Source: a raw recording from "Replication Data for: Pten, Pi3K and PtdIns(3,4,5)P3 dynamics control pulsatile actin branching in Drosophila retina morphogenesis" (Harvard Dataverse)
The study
The authors film living Drosophila retinas (pupal, inferred) by confocal microscopy, mostly one projected stack a minute for about an hour. They compare wild-type eyes with pten3, Pi3K21B and Rac1 Rac2 mutants, Rac1 overexpression and Pi3K-CAAX clones, using reporters of junctions, F-actin, myosin II, Abi, PIP3, Rac1, Pi3K and Pten. In general, each ommatidium has four cone cells inside two primary pigment cells, surrounded by lattice cells and bristles; the frames carry no labels identifying them.

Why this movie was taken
It is one of several F-actin recordings of eyes mutant for Rac1 and Rac2 (EGUF method), deposited alongside wild-type and other genotypes for comparison. Grey is Utrophin::GFP, which reports F-actin; single channel, single panel, face-on view. There are 60 frames, 60 s apart (0 to 59 min), 0.106 µm per pixel. It is an excerpt: frames 25-84 of the acquisition, with time 0 the first shown. No stimulus is recorded; exact age is unknown. Stacks were z-aligned, smoothed and projected, so depth is lost; the display is downscaled, with fixed contrast. The eye is curved and the slab thin, so dark edges, changes in visible area or fading may reflect focus drift or bleaching, and whole-field jumps are probably movement. Brightness cannot be compared between movies.

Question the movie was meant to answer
How is F-actin distributed in a retina mutant for Rac1 and Rac2, and does it change over about an hour?

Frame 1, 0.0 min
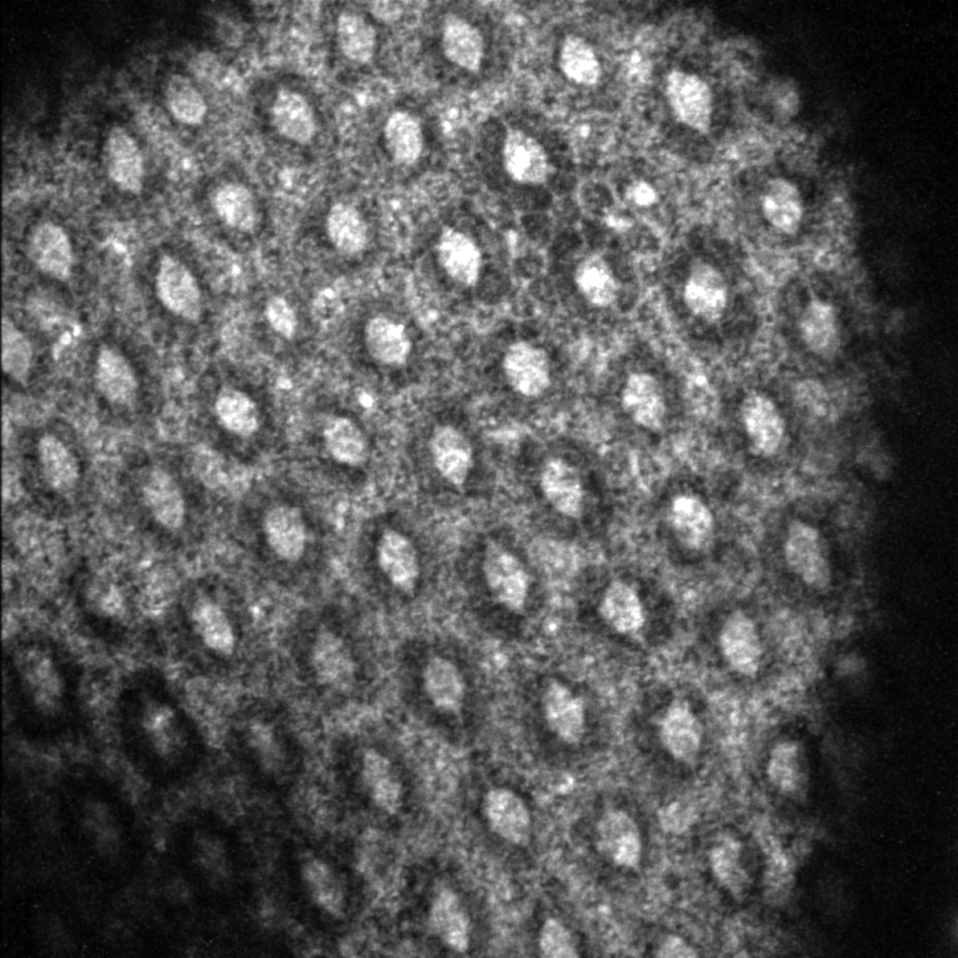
This is a living fly retina, a single-layered epithelium of repeating ommatidia. In each one, four cone cells and two primary pigment cells sit above the photoreceptors, and lattice cells and bristle groups are shared between neighbours. In epithelia like this, myosin II shortens cell contacts, while Rac, acting through the Abi-containing WAVE complex and Arp2/3, builds branched actin that can push contacts out again; PIP3, made by Pi3K and removed by Pten, can feed into Rac. With Rac1 and Rac2 both mutant, the recording asks where F-actin still assembles and whether it remodels over an hour.

At the start, the ommatidial array is largely regular, so basic patterning has survived. Utrophin::GFP shows F-actin concentrated in one compact, lobed core per ommatidium, probably cone cell or photoreceptor apices, which the projection cannot separate. An actin-poor collar, perhaps primary pigment cells, surrounds many cores. The tissue between carries a diffuse, grainy mesh with scattered puncta, some possibly bristle cells, rather than a crisp continuous lattice of contacts. One patch shows small rounded outlines, possibly lattice cells. The missing contact lines could reflect Rac loss or simply the imaging depth, and the dim lower-left region probably lies out of focus on the curved eye.

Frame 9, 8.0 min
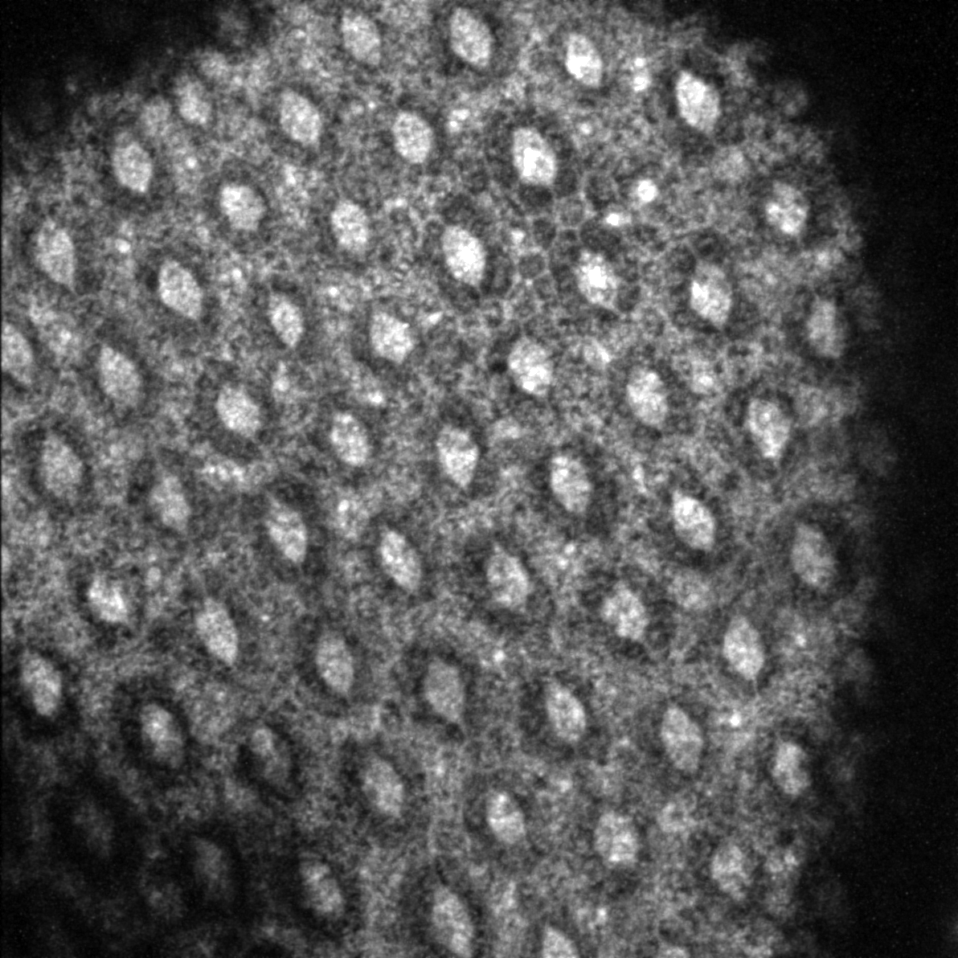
The mutant retina holds its architecture over these eight minutes: each ommatidium keeps its neighbours, its F-actin-rich core and its actin-poor collar, and core size and spacing do not change. Averaged over several minutes, most cores are spindle-shaped, and a thin actin line crosses the collar from each tip. That fits the two contacts between a pair of primary pigment cells, with cone cells probably contributing the core.

Between ommatidia, compact F-actin foci, about twice as bright as the mesh, stay beside the same cores, so some actin here is stable without Rac1 and Rac2. Bristle cells are a likely home, though no marker shows it. The brightest compact spot, near the rounded outlines, sits where the array should hold an ommatidium and is probably a small core.

The rounded outlines, thin actin rims around actin-poor interiors, fit cortical actin in cells cut in cross-section. Single profiles seem to come and go, but the averaged pattern is steady, so much of that flicker is noise rather than filament turnover. Cores at the dim lower-left margin become clearer, which suggests a focus shift rather than new actin assembly.

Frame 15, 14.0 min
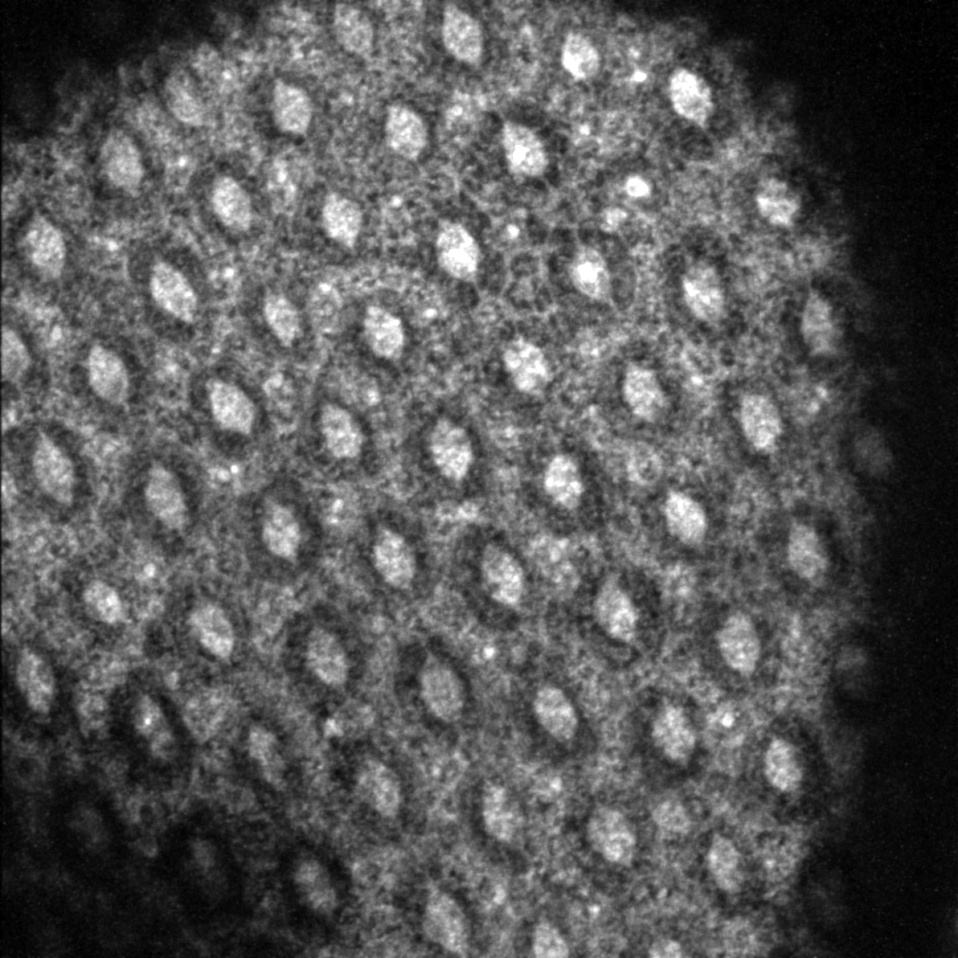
The mutant retina still shows no neighbour exchange or directed change in ommatidial shape; the array moves slightly as a unit. The actin-poor collars hold a steady width of about 2.3 µm around nearly every in-focus ommatidium, so the primary pigment cells neither expand nor shrink. Beside the patch of rounded profiles, one collar is bounded by a thin, partial F-actin rim. This fits a primary pigment cell pair with cortical actin at its outer border, so some contact actin probably persists without Rac1 and Rac2. Cores at the upper-left margin blur over the same interval, a sign that the optical section is changing.

Next to the small core near that patch, a compact punctum is bright until about 10 minutes, then weakens gradually by roughly a sixth, while the core itself holds its F-actin. This could be local actin disassembly, or a small structure leaving the thin slab. The rounded profiles remain as a group; their single-frame rims look unsteady, but noise accounts for much of that.

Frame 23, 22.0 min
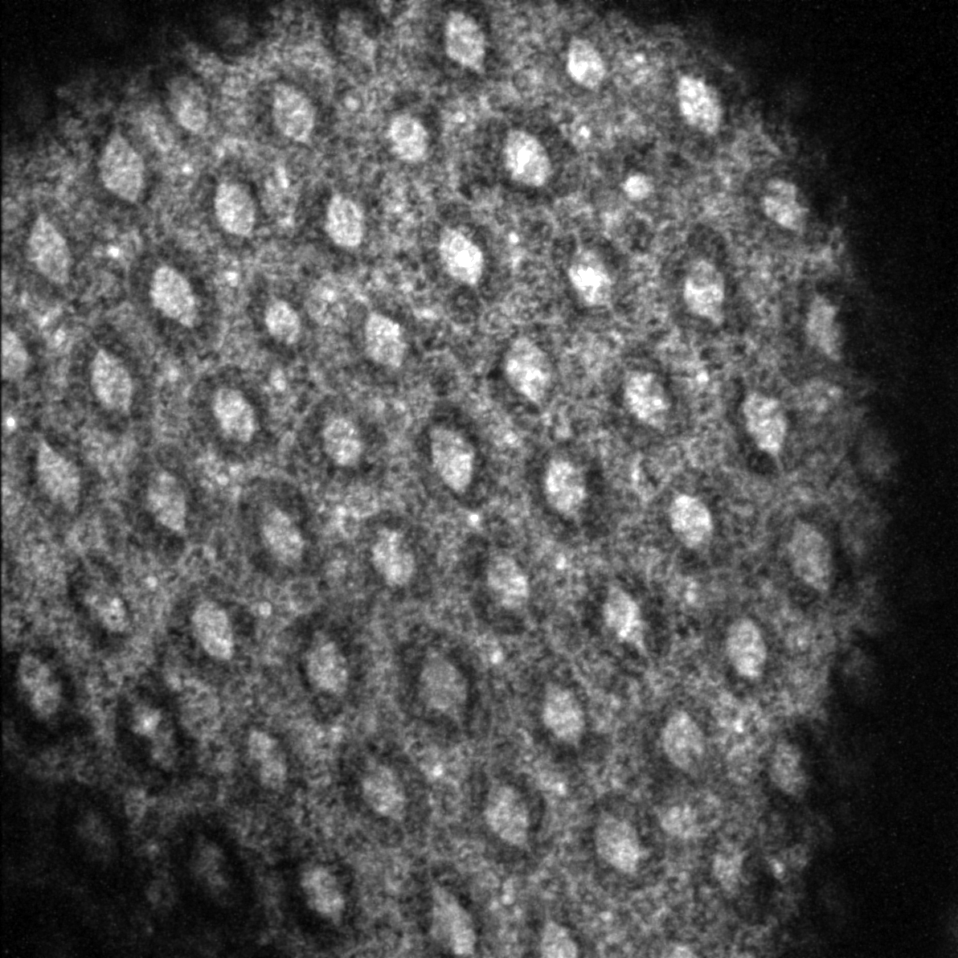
The mutant retina still keeps every ommatidium in its place, and the F-actin outlines between them lose some contrast without disappearing. In the patch of rounded profiles, thin rims are sharpest at about 15 to 18 minutes, when they join into a mesh that reaches around the neighbouring ommatidia. By 22 minutes the mesh is about five per cent weaker in contrast and looks grainy in single frames, yet the averaged outlines still show rounded profiles in the same patch. Cortical filaments could be thinning or rearranging. However, the change spans several cells while the array shifts slightly and an ommatidium at the upper margin blurs, so a changing optical section is at least as likely.

The small core near the patch keeps its size and its F-actin. The punctum beside it remains weak, apart from a sharp point in single frames near 15 and 19 minutes. Larger cores stay F-actin-rich and show no consistent shape change.

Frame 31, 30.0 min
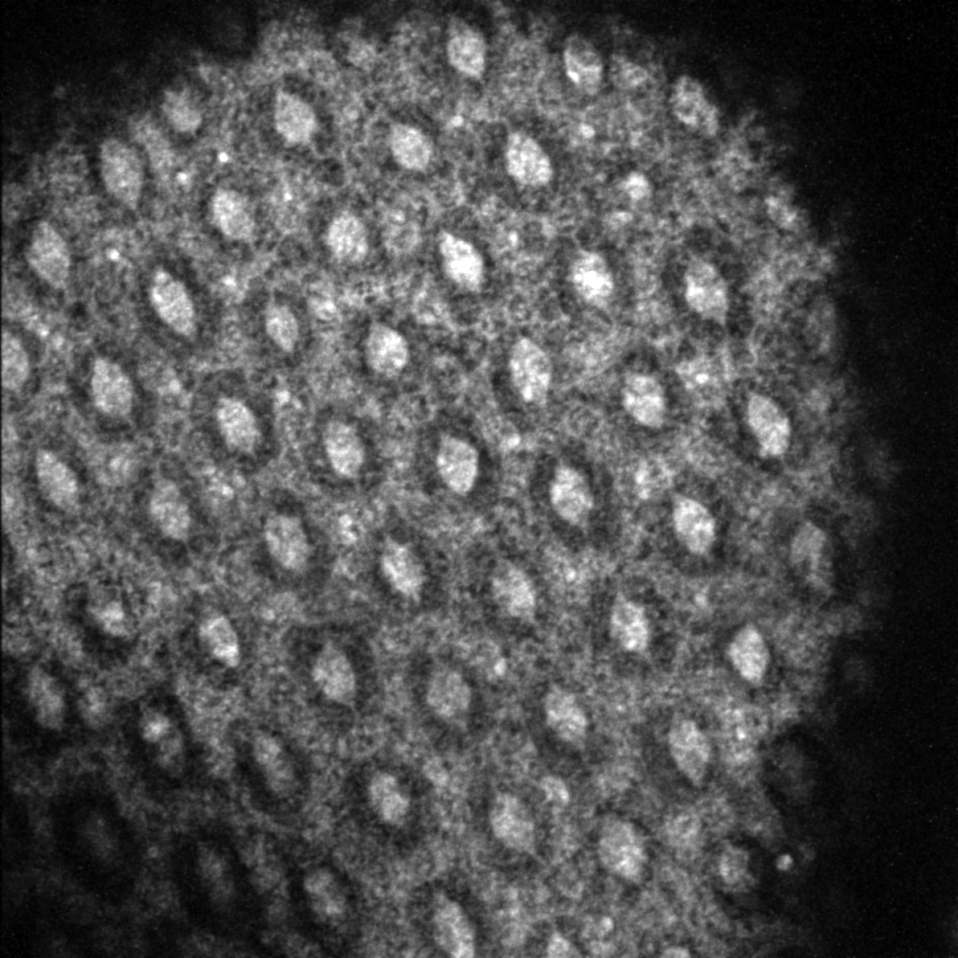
The Rac1 Rac2 mutant retina again keeps every in-focus ommatidium in place beside the same neighbours, and its cores stay F-actin-rich without a directed change in shape. Collars keep their width. From about 26 minutes the visible eye shrinks as cores at the right and upper-right margins fade. Those cells have probably left the thin optical section as the curved eye shifted, rather than losing their F-actin, because central cores keep theirs.

The small core near the rounded profiles, ringed by other ommatidia, stays compact, briefly with an actin-poor surround. It dips slightly at 30 minutes, by an amount that noise or a small depth change could produce.

The foci between ommatidia are the steadiest actin outside the cores: the one beside the ommatidium to the left of the patch, and another to its right, hold position throughout these minutes at about twice the brightness of the mesh. That favours bundled filaments over turnover of a dynamic network. Rims around rounded profiles remain faint and hard to follow in single frames.

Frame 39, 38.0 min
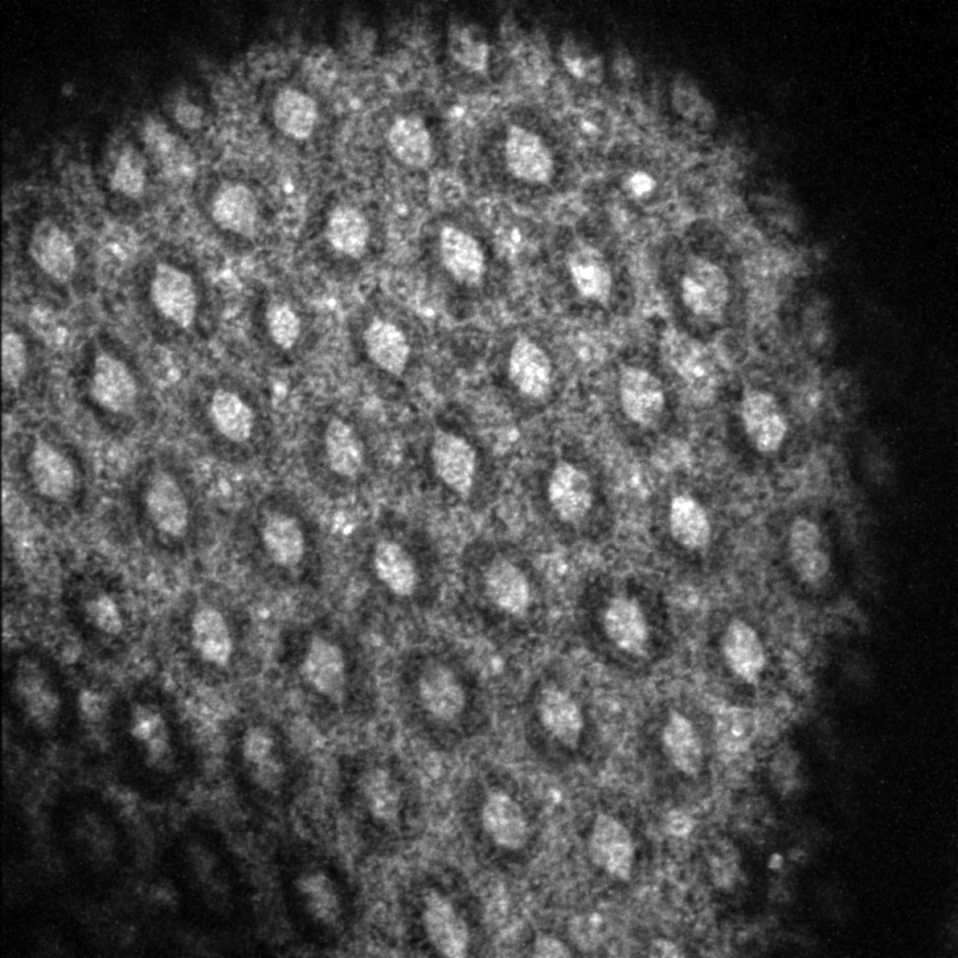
The mutant retina still exchanges no neighbours, and its ommatidial cores stay F-actin-rich without a directed change in shape. The actin-poor collars stay about 2.2 to 2.3 µm wide on both sides of the eye, and neighbouring cores stay about 11.6 µm apart, so the primary pigment cells are not expanding. Cores at the upper margin continue to fade, probably because they leave the optical section. The small core near that margin is back to its usual contrast by 31 minutes.

The foci between ommatidia form a pattern. They recur at the same corner beside many ommatidia, and most keep their place throughout these minutes, sometimes looking like short rods. A regular array of this kind matches bristle groups, which share alternate corners of the ommatidial lattice, although no marker confirms it. It also suggests that this actin is assembled, or at least kept, without Rac1 and Rac2. The surrounding mesh carries faint rounded outlines but no crisp cell borders in single frames.

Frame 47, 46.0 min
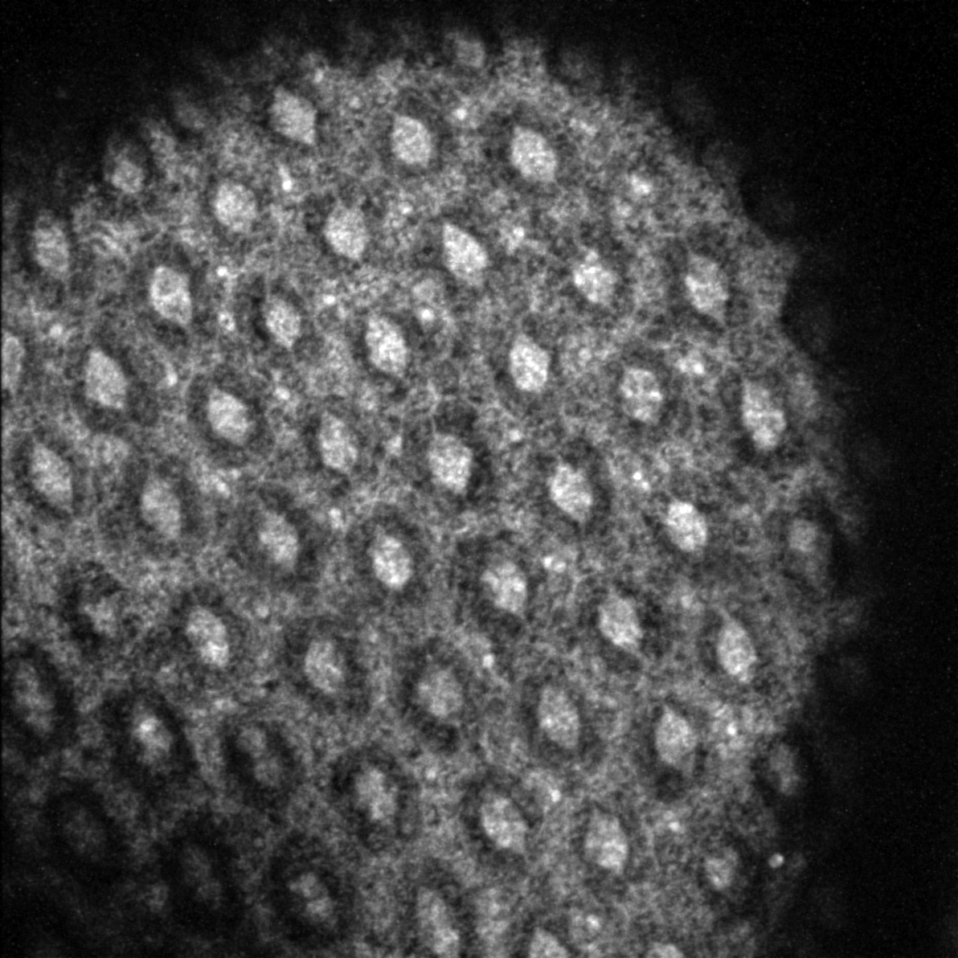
The mutant retina still keeps its ommatidial lattice, with no neighbour exchange. The clearest local change is in the compact core near the upper-right margin: it stays F-actin-rich through 43 minutes, then shrinks and loses about a third of its contrast by 45 to 46, while the larger cores just inside it remain bright. Its actin could be disassembling. A small or tilted core would also slip out of the thin slab before its neighbours, and cores along the upper margin fade too. Collars at the right narrow slightly, by about 0.1 µm, which argues against expansion of the primary pigment cells.

Between ommatidia, F-actin briefly forms strands, including an arc that links foci above one central core at 43 minutes and is weaker by 45, and a striated patch near the left margin at 46. Short-lived cortical or basal bundles are possible, as is a changing section. The compact foci outlast these strands at unchanged positions, supporting stable, probably bristle-associated actin without Rac1 and Rac2.

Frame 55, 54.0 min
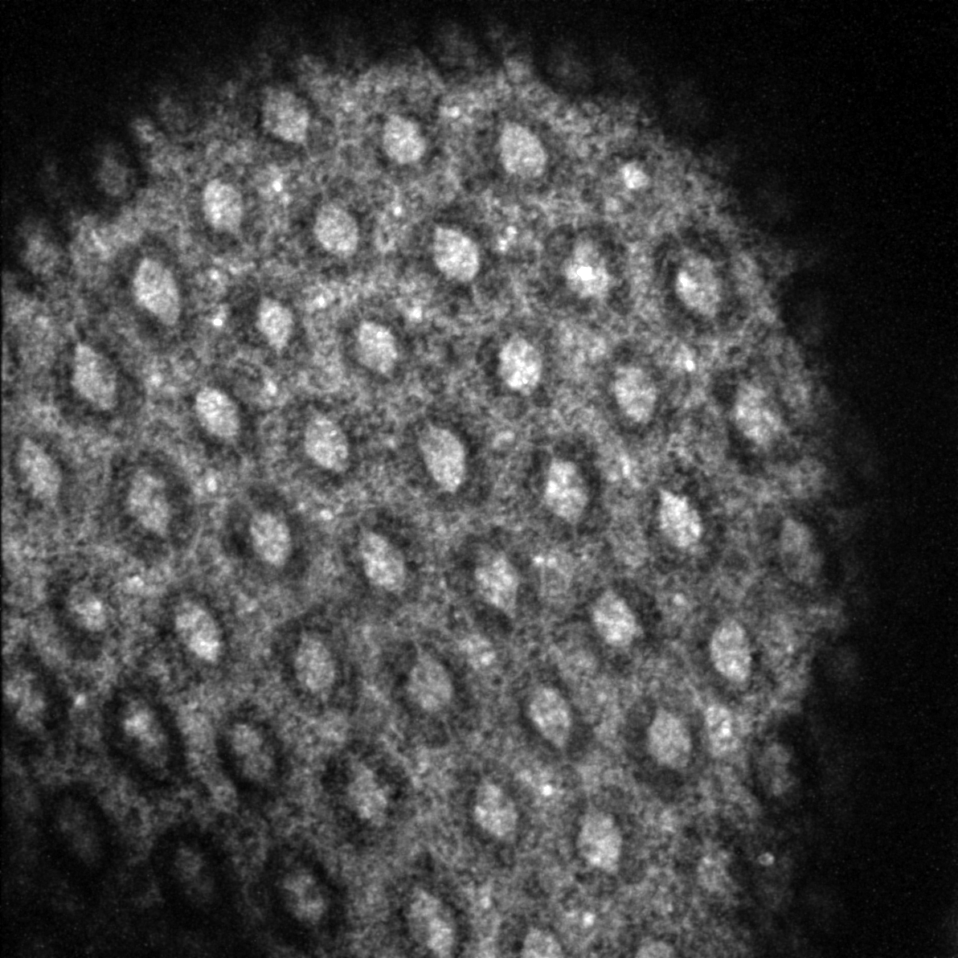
The mutant retina keeps its ommatidia in place, and its most stable F-actin outside the cores is in the compact foci between them. Several foci around the small central ommatidium hold the same positions relative to neighbouring cores throughout these eight minutes, although their brightness and apparent shape fluctuate. Their recurrence at alternate corners of many ommatidia strengthens the case for bristle-group actin, still without a marker. Such persistence suggests bundled filaments that do not depend on Rac1 and Rac2. The mesh around them keeps a faint averaged pattern of rounded profiles, although single frames look grainy.

The compact core near the upper-right margin dims further, to a minimum near 48 minutes, and regains its size and most of its contrast by 53 to 54, so about eight minutes of dimming was not lasting disassembly. Collars near it become slightly more distinct as cores at the upper-left margin blur and some at the lower left sharpen. Because the array also shifts slightly, a tilted or moving optical section explains this better than pigment-cell expansion. The striated patch at the left margin is no longer evident.

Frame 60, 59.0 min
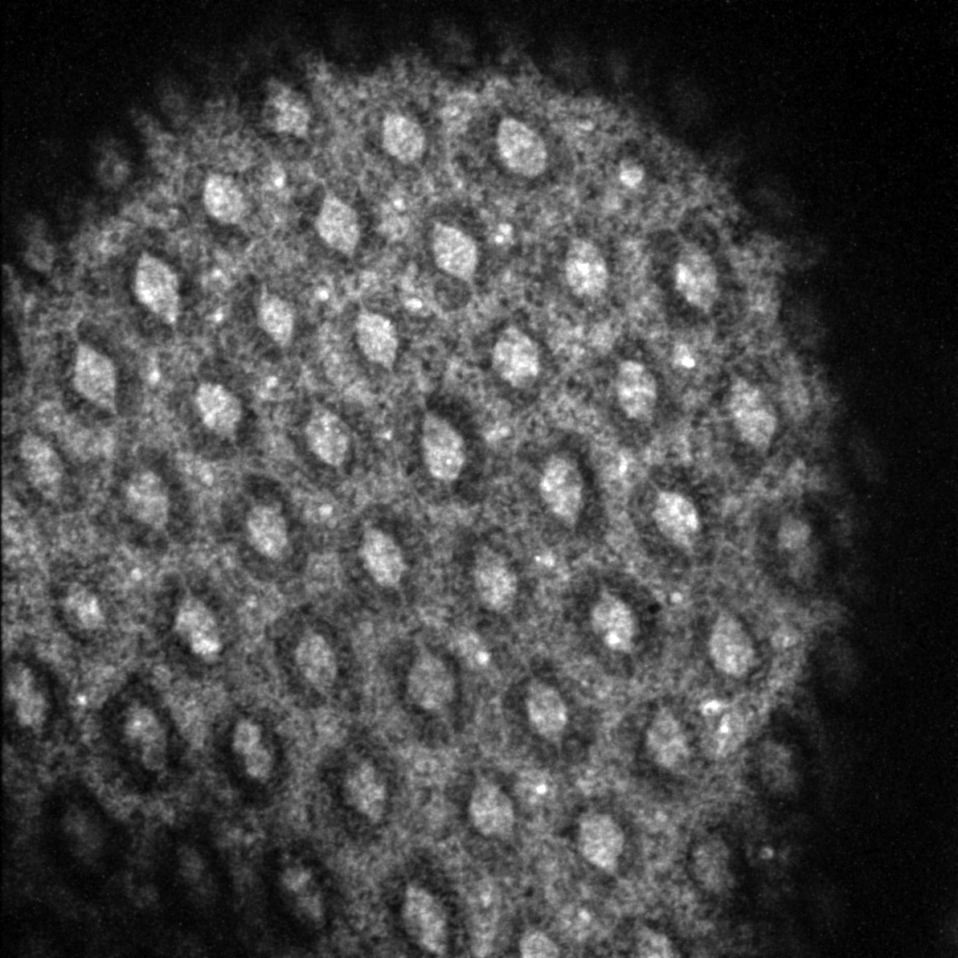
The mutant retina ends the hour with its ommatidial lattice intact and no neighbour exchange. Several cores toward the upper left look sharply pointed at opposite ends at 59 minutes, but averaging over these last minutes shows two tips on most cores, so the sharpening is a clearer view rather than a new shape. A thin actin line runs from each tip across the collar. These lines are probably the contacts where the two primary pigment cells meet around the cone cells, which favours cone-cell actin at the core surface and shows that F-actin still marks those contacts without Rac1 and Rac2.

Below one central core, a small actin-poor profile with a thin rim emerges from about 57 minutes and is clear at 59, probably a cell, or the end of a pigment cell, cut in cross-section. Paired foci beside that core persist throughout, consistent with stable bundles, perhaps in bristle cells.

Overall, F-actin without Rac1 and Rac2 stays concentrated in cores, regularly spaced foci and thin, low-contrast contact lines. Noise and shifting depth prevent reading the flicker of those lines as the effect of Rac loss.

